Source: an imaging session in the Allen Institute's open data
# In a running mouse's visual cortex, most inhibitory cells prefer a faint stimulus

Inhibition is often pictured as a brake that presses harder as the input grows. In the upper layers of this mouse's primary visual cortex, most inhibitory neurons did the opposite. A drifting grating of only 10% contrast excited nine in ten of them. At 80% contrast their average response was about a fifth as large, and as many cells were suppressed as excited.

The suppression was not a fixed property of the cells. It weakened sharply when the same grating appeared among other strong gratings. It vanished about 40 minutes into the session, when the interneurons began to respond as though the screen had faded, although the mouse kept running. Cells that the grating had pushed down were then driven up by it. Whether a grating suppresses these interneurons seems to depend on its effective strength in the circuit, and not just its contrast on the screen.

## The circuit and the experiment

Cortical interneurons come in several families. Parvalbumin (PV) cells inhibit the cell bodies of excitatory neurons, and somatostatin (SST) cells inhibit their dendrites. Cells containing vasoactive intestinal peptide (VIP) mainly inhibit SST cells, which inhibit them in return. Layer 1 has further types of its own. Here all the families were targeted together with the calcium indicator jGCaMP8s. The recording therefore surveys inhibition as a whole, but cannot name any cell's family.

It covers 587 cells in a column 400 µm wide, in eight planes from 36 to 326 µm deep, which is roughly layer 1 to the top of layer 4. Each plane was imaged about 9.5 times a second. The mouse, a female of five and a half months, belonged to a learning study but had no task in this session. She ran for 93% of the hour, typically at 20 cm/s, so everything below describes an active animal.

Gratings drifted in one of eight directions for two seconds, with one second of grey between them. In the first 14-minute block, contrast varied from 5% to 80% at a drift rate of one cycle per second (1 Hz). In the second, contrast stayed at 80% and drift rate varied from 1 to 15 Hz. After six minutes of grey screen, both blocks were repeated. Gratings were logged only by number, so each one's contrast and rate are inferred from the protocol and the responses.

A response here is the change in a cell's fluorescence from just before the grating, as a percentage of its baseline brightness (ΔF/F). "Excited" and "suppressed" mean a statistically reliable rise or fall. Numbers come from the first two blocks unless stated otherwise.

## Contrast splits the interneurons into unequal camps

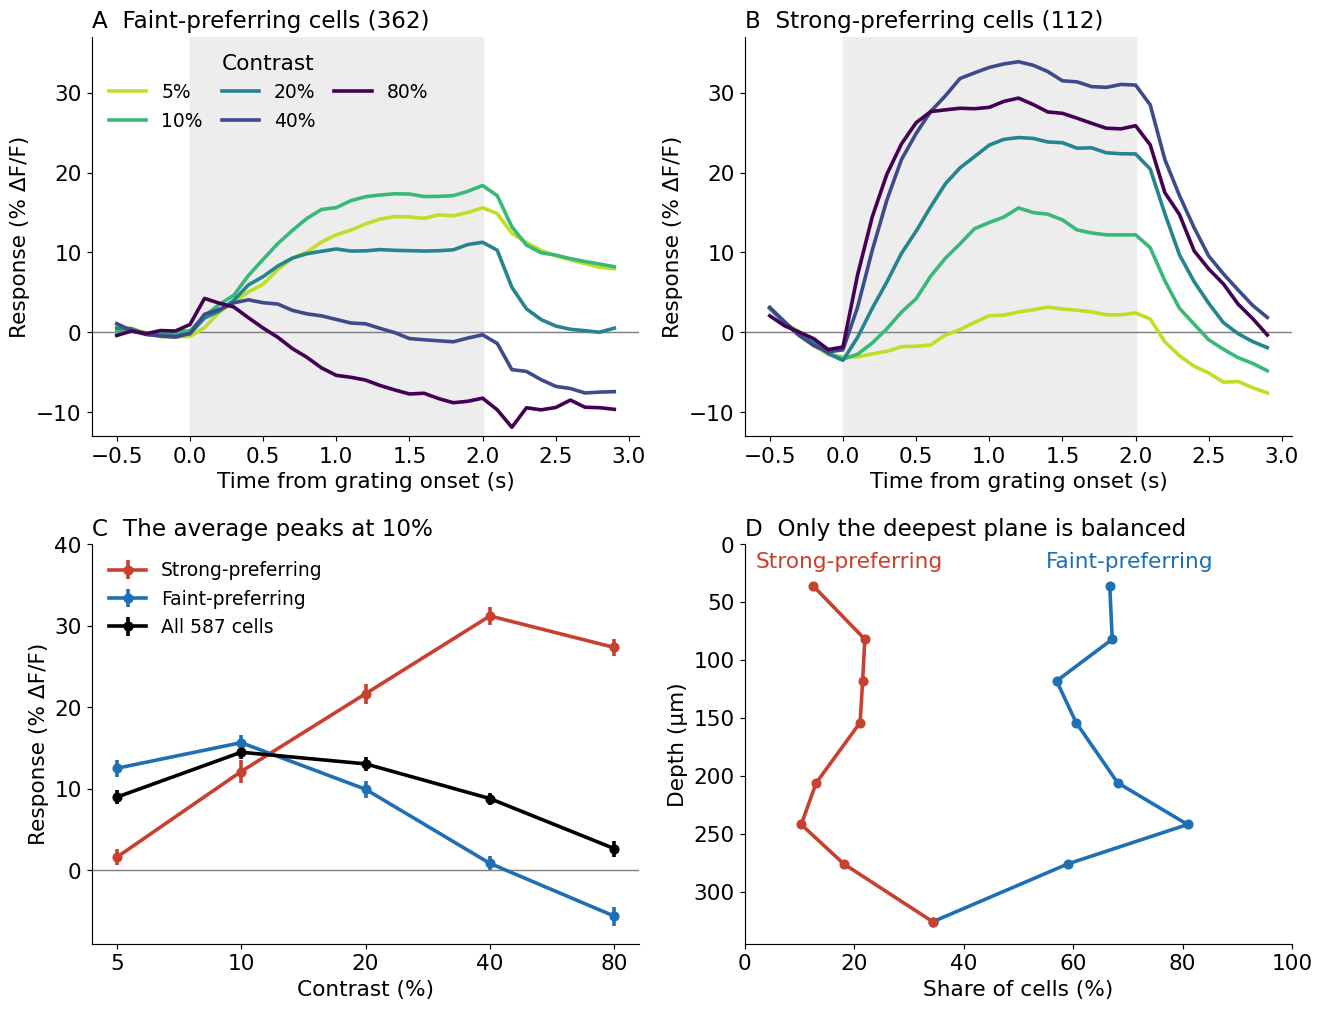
**Faint-preferring cells outnumber strong-preferring cells three to one.** The average interneuron responded with 9.0% ΔF/F at 5% contrast, peaked at 14.5% at 10% contrast, and fell to 2.7% at 80%. The 10% grating excited 528 cells and suppressed none. The 80% grating excited 179 and suppressed 185, of which 158 had been excited by the faint one.

In all, 362 cells (62%) responded more to contrasts of 5–10% than to 40–80%, and 112 (19%) did the reverse. The camps are the two ends of a continuum, but a cell's place on it was dependable: preferences in the two halves of the block correlated at 0.92. Faint-preferring cells made up 57–81% of every plane down to 276 µm. Only at 326 µm were the camps equal, at 34% each. The share of cells suppressed by the strongest grating fell from 40% in the upper four planes to 12% in the deepest.

Running speed does not account for the split, since it was 19–20 cm/s at every contrast. The surrounding mesh of inhibitory axons and dendrites also preferred faint gratings, and its light mixes with that of the cell bodies. But 57% of cells still preferred faint gratings with that light subtracted in full, and 105 dimmed at 80% contrast even with it left in.

Each response also depends on the grating before it. The 80% grating lowered faint-preferring cells by 15% ΔF/F after a 5% grating, but no further after another 80% grating had already pushed them down. Measured against the 13 occasions when a grating was simply omitted, 349 cells were still excited at 10% contrast and 184 were suppressed at 80%.

Earlier work with the same kind of grating found that VIP cells respond at low contrast and SST cells at high contrast. It also found that layer 2/3 excitatory cells favour low contrast more than deeper ones do (Millman et al., 2020, eLife). The surprise here is the size of the faint-preferring camp. VIP cells are a minority of interneurons and are unlikely to make up 62% of this sample. My guess is that the camp includes many PV and layer 1 cells that follow the excitatory activity around them.

**At high contrast, one camp rises quickly and the other sinks slowly.** At 80% contrast, strong-preferring cells reached half their peak in about 0.2 seconds, against more than 0.6 seconds at 10%. Faint-preferring cells, which climbed for a second or more at low contrast, now fell through most of the grating and ended 8% ΔF/F below their starting level. The small bump before their fall is probably stray light from the mesh. It was nearly three times as large in the dimmest cells as in the brightest, and all but disappeared when that light was subtracted in full.

This timing would fit a minority that responds first and then shuts the majority down. It could do so directly, or by quieting the excitatory cells that feed them. The second route is plausible because mouse visual cortex is known to be stabilised by inhibition, a regime in which extra drive to interneurons can end up lowering their firing (Sanzeni et al., 2020, eLife).

Two observations argue against a simple seesaw. Strong-preferring cells responded most at 40% contrast, where the majority hardly fell. And across repeats of the same grating, cells in opposite camps were almost uncorrelated (0.06, or zero without the mesh's light), where direct opposition alone would make them negatively correlated. Pairs within the faint-preferring camp correlated at 0.22, and pairs within the other at 0.13.

## Fast motion suppresses the majority and spares a mostly deep minority

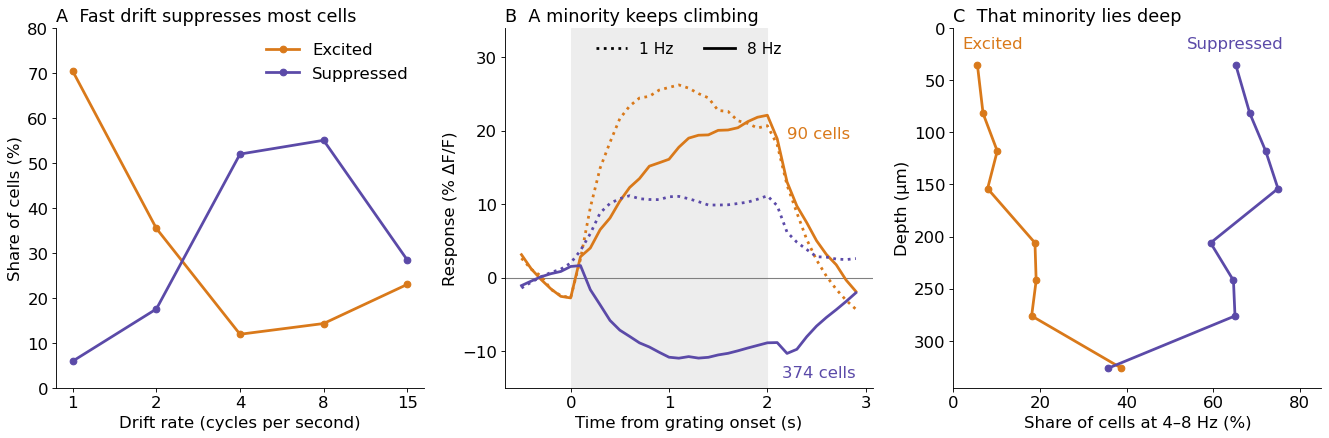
**At 4–8 Hz, most of the inhibitory population turns down.** In the drift-rate block, a 1 Hz grating excited 70% of cells and suppressed 6%. At 8 Hz it excited 14% and suppressed 55%. The average response went from +14.2% ΔF/F to −3.6%. Taking 4 and 8 Hz together, 374 cells were suppressed, or 253 when measured against omitted gratings. They included 170 of the 185 cells suppressed by high contrast in the previous block. At 15 Hz the suppression eased.

Ninety cells were excited at 4–8 Hz, and most lay deep. They made up 8% of the cells above 200 µm, 23% of those below, and 39% of the deepest plane. On the grey screen they were about a third as active as in this block. At 1 Hz their response peaked after about a second and then sagged. At 8 Hz it climbed from 10% ΔF/F at half a second to 22% when the grating ended. Steady firing would give much the same climb, because their calcium signal takes about 0.7 seconds to decay.

Their depth and their preference for strong gratings over grey would suit SST cells. That identity is a guess, and these cells cannot be the whole cause of the suppression. They were at least as active at 1 Hz, when the majority rose. More probably, fast gratings give the majority less excitation while inhibition from the deep minority persists, so that the balance tips negative.

## One grating, opposite responses

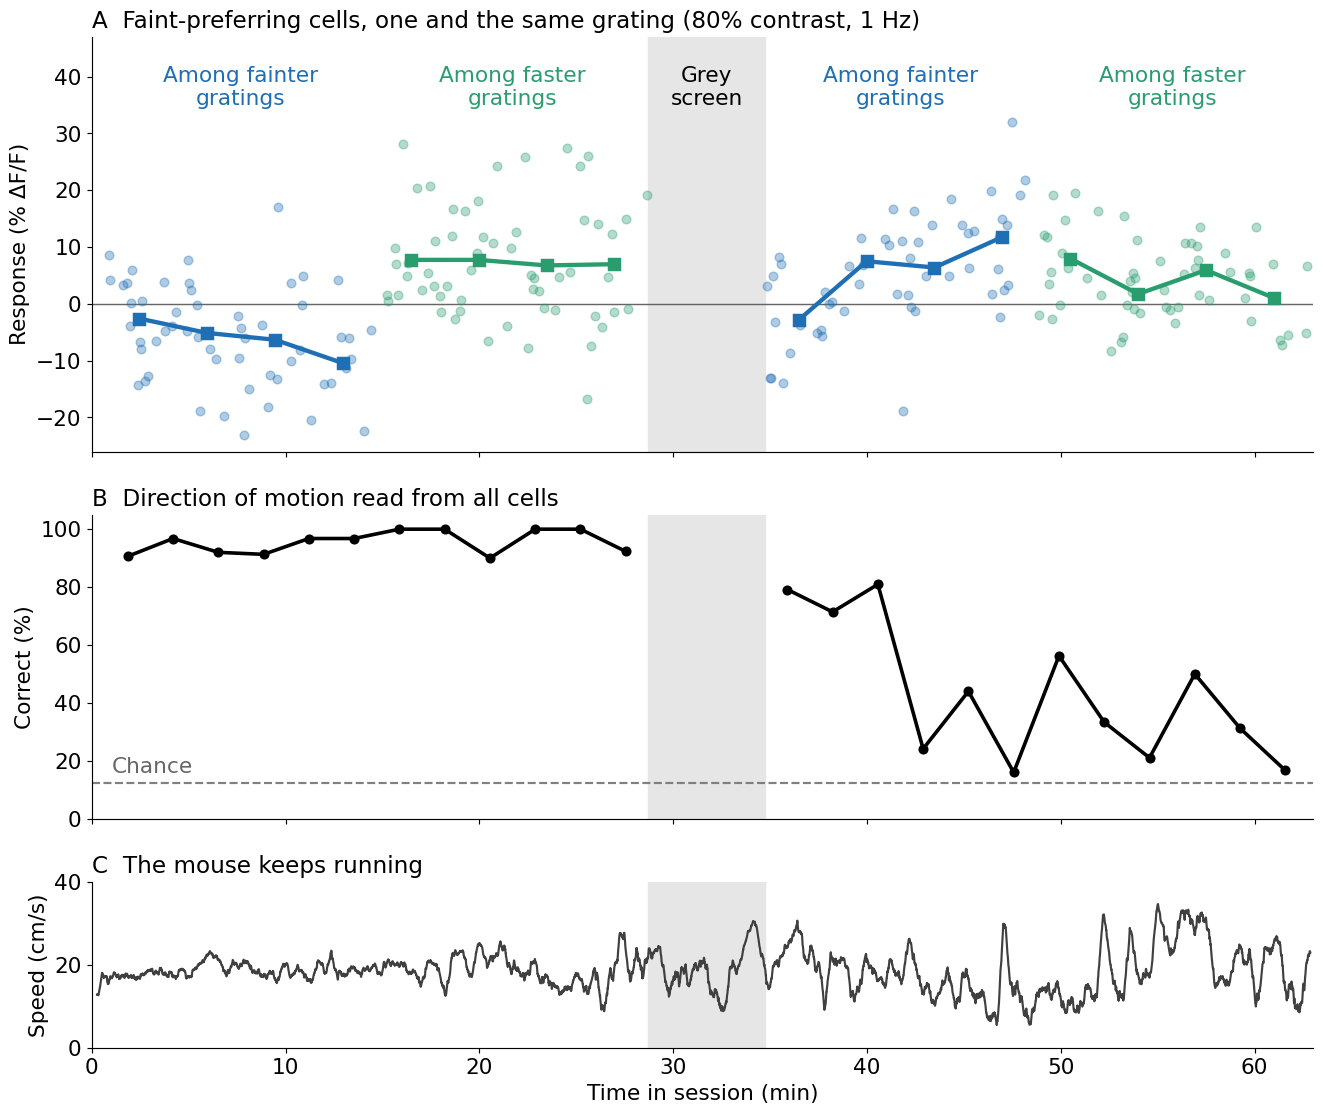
**Recent experience lifts much of the suppression.** The 80%, 1 Hz grating appeared in both kinds of block. In the figure, each dot is one showing of it and the squares are averages. Among fainter gratings, faint-preferring cells fell by 5.6% ΔF/F when it appeared. Among equally strong, faster gratings, they rose by 7.4% (standard errors 1.2 and 1.3). Of all 587 cells, 399 responded more in the second setting and 16 responded less. Of the 185 cells it had suppressed, 74 now rose and only 31 still fell.

That rise need not mean the grating was driving them. Faint-preferring cells also rose by 11% ΔF/F during the five omissions in this block, presumably recovering from the preceding gratings, against 1.5% during the eight in the first block. Measured against all 13 omissions, only 17 of the 185 cells were excited, and the number suppressed was halved.

The change was quick. The last ten showings in the first block averaged −10% ΔF/F, and the first ten in the next averaged +8%. The difference between blocks remained after allowing for starting level, running speed and elapsed time. When the mixed contrasts returned after the grey screen, suppression returned too for the first three minutes, in 64 of the original 185 cells, with none of them excited. That return rests on only 12 showings.

Contrast adaptation is a likely mechanism. In excitatory cells of mouse visual cortex, a high-contrast environment makes the population treat a grating as though its contrast were lower (Tring et al., 2024, Journal of Neurophysiology). For a cell that prefers faint gratings, that would mean a larger response. In keeping with this, the pattern of activity evoked by the 80% grating now best matched the earlier pattern for 40% (correlation 0.77, against 0.67 for 80%). Strong-preferring cells also rose more slowly, reaching half their peak in 0.3 seconds instead of 0.2.

The match is imperfect. The average response, 14.2% ΔF/F, was well above the 8.8% that a real 40% grating had produced. The two blocks also differed in speed as well as contrast, so adaptation to fast motion may contribute.

**Late in the session, the interneurons behave as if the image had faded.** For the first half hour, they identified which of the eight directions was shown on 95% of trials with slow, clearly visible gratings. After minute 41, the same read-out was right on 33%. A read-out fitted afresh to the late activity reached only 55%. Differences between a cell's responses to the various directions shrank at every depth, to about two-fifths of their earlier size overall, and what remained bore little resemblance to the earlier tuning.

A failing indicator would shrink all responses towards zero. Instead, many changed sign. In the late part of the second contrast block, the 80% grating raised the faint-preferring cells by 9.3% ΔF/F, well above omissions, and it was now their best contrast. It excited 101 of the 185 cells it had first suppressed. Strong-preferring cells dropped from 27% to 16% ΔF/F and took twice as long to rise. In the final block, 4–8 Hz gratings suppressed only nine cells.

The population's pattern at 80% was now closest to its earlier response to 20% contrast (correlation 0.46, against 0.26 for 80%). But more than contrast had changed. This grating's direction was identified on only 45% of trials, against over 90% for a real 20% grating earlier.

The mouse had not settled down to rest. Her running became more erratic, but averaged 19 cm/s on these trials against 20 earlier. On fast-running trials alone, accuracy still fell from 96% to 32%. The focal planes did drift by 10–14 µm over the hour, which must have altered some cells' signals. Yet the 73 cells whose brightness stayed steady lost just as much tuning as the rest. The loss also came and went, which steady drift would not do. Around minutes 52–56, only 7 of 38 gratings were identified. In the next two and a half minutes, 12 of 16 were.

My best guess is that less of the image was reaching the retina, through a partly closed eyelid or a film over the eye. A change of brain state that running does not reveal is also possible, and no record of the eye was available to decide. If the input did weaken, the episode fits the contrast result: a strong grating made faint excites the cells it used to suppress.

## What the population carries and shares

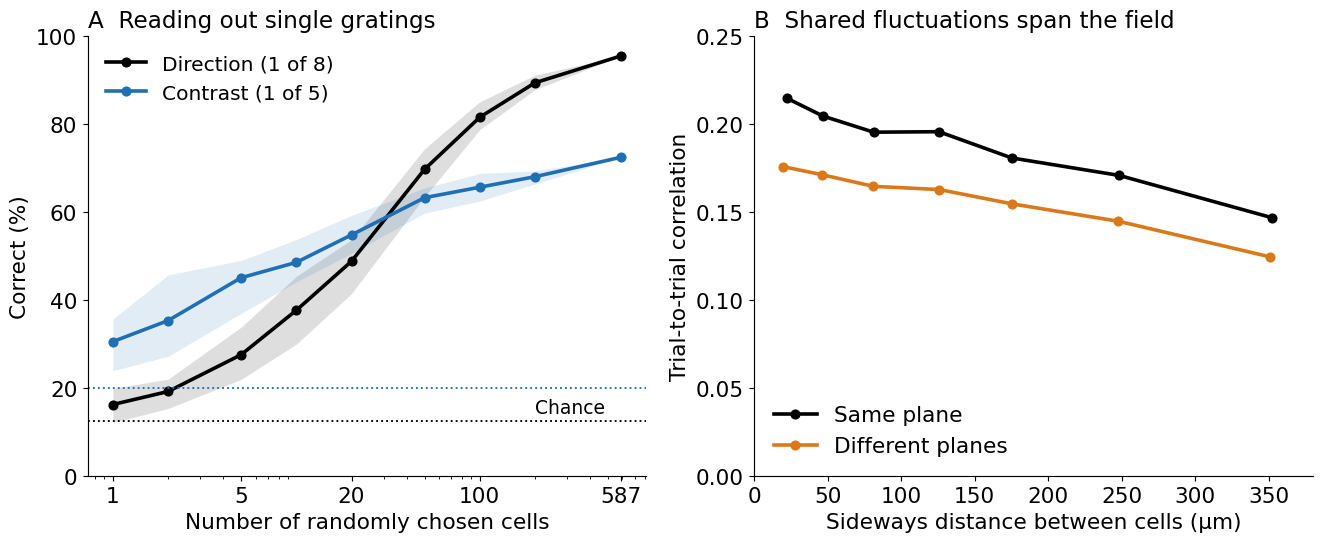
**A few cells report stimulus strength, while direction takes dozens.** Five randomly chosen interneurons told faint gratings from strong ones on 83% of held-out trials, and two perpendicular directions apart on 70%, where chance is 50%. Naming the exact contrast among five was harder and levelled off early, at 63% with 50 cells and 72% with all of them.

Direction accounted for only 15% of the variation in a typical cell's responses, but these modest biases added up. For slow, clearly visible gratings, twenty cells named the direction on 49% of trials, 50 cells on 70%, 100 cells on about 82% and the whole population on 95%, where chance is 12.5%. Nine of the population's 13 errors were the exact opposite direction, which has the same stripe orientation.

Sixty cells from layer 1 alone reached 68%, against 79% for sixty from the deepest plane. Even at 5% contrast, the full population was right on 64% of trials. The mouse's own changes in speed gave only 21%, so running is not the main source of this information.

The likely reason for the difference is that contrast moves large groups of cells together, so that extra cells mostly repeat the same message. Direction biases vary more from cell to cell, perhaps because each interneuron samples a different set of tuned excitatory neighbours.

Part of the direction bias was shared, however. In the six planes down to 242 µm, 65% of cells responded least to the same one of the four stripe orientations. Tuning was about as similar between any two of these planes as within one (correlation about 0.3). The deepest plane did not share the bias (0.04), perhaps because its cells draw on different inputs.

**Fluctuations are shared across the whole column.** One common fluctuation carried 20% of the trial-to-trial variability, and 94% of cells followed it in the same direction. Within a plane, cells less than 60 µm apart correlated at 0.21, and cells more than 200 µm apart still correlated at 0.16. Correlation also fell with vertical separation, from 0.17 in adjacent planes to 0.12 in planes more than 200 µm apart. Light from the mesh probably inflates these values. With it subtracted in full, the common fluctuation carried 14%, and near and far pairs correlated at 0.13 and 0.10.

The two contrast camps were intermingled. Close neighbours belonged to the same camp 68% of the time, and distant cells 65% of the time. Similarity of direction tuning also changed little with sideways distance.

Running speed explained little of the shared activity. The typical cell's correlation with speed was 0.08. Fifty cells predicted about a fifth of the moment-to-moment variation in speed, and all the cells together about a third. This does not contradict the well-known difference between rest and running, because this mouse hardly rested. The common fluctuation may reflect arousal or swings in local excitatory activity, though small movements of the brain cannot be excluded.

## What this suggests about inhibition

In this one mouse, stronger stimuli changed which interneurons were active. Faint gratings engaged a broad majority, including cells in layer 1. Strong or fast gratings left the activity to a minority, which for fast motion lay mostly deep. The point of handover moved with recent stimulation and with whatever weakened the visual responses late in the hour.

Calcium in cell bodies does not measure the inhibition that excitatory cells receive, and a few strongly active interneurons could outweigh many quiet ones. Still, the session shows that "suppressed by contrast" describes a cell under particular conditions. Within one hour, the same grating suppressed a group of neurons, loosened its hold, suppressed them again and finally excited them.

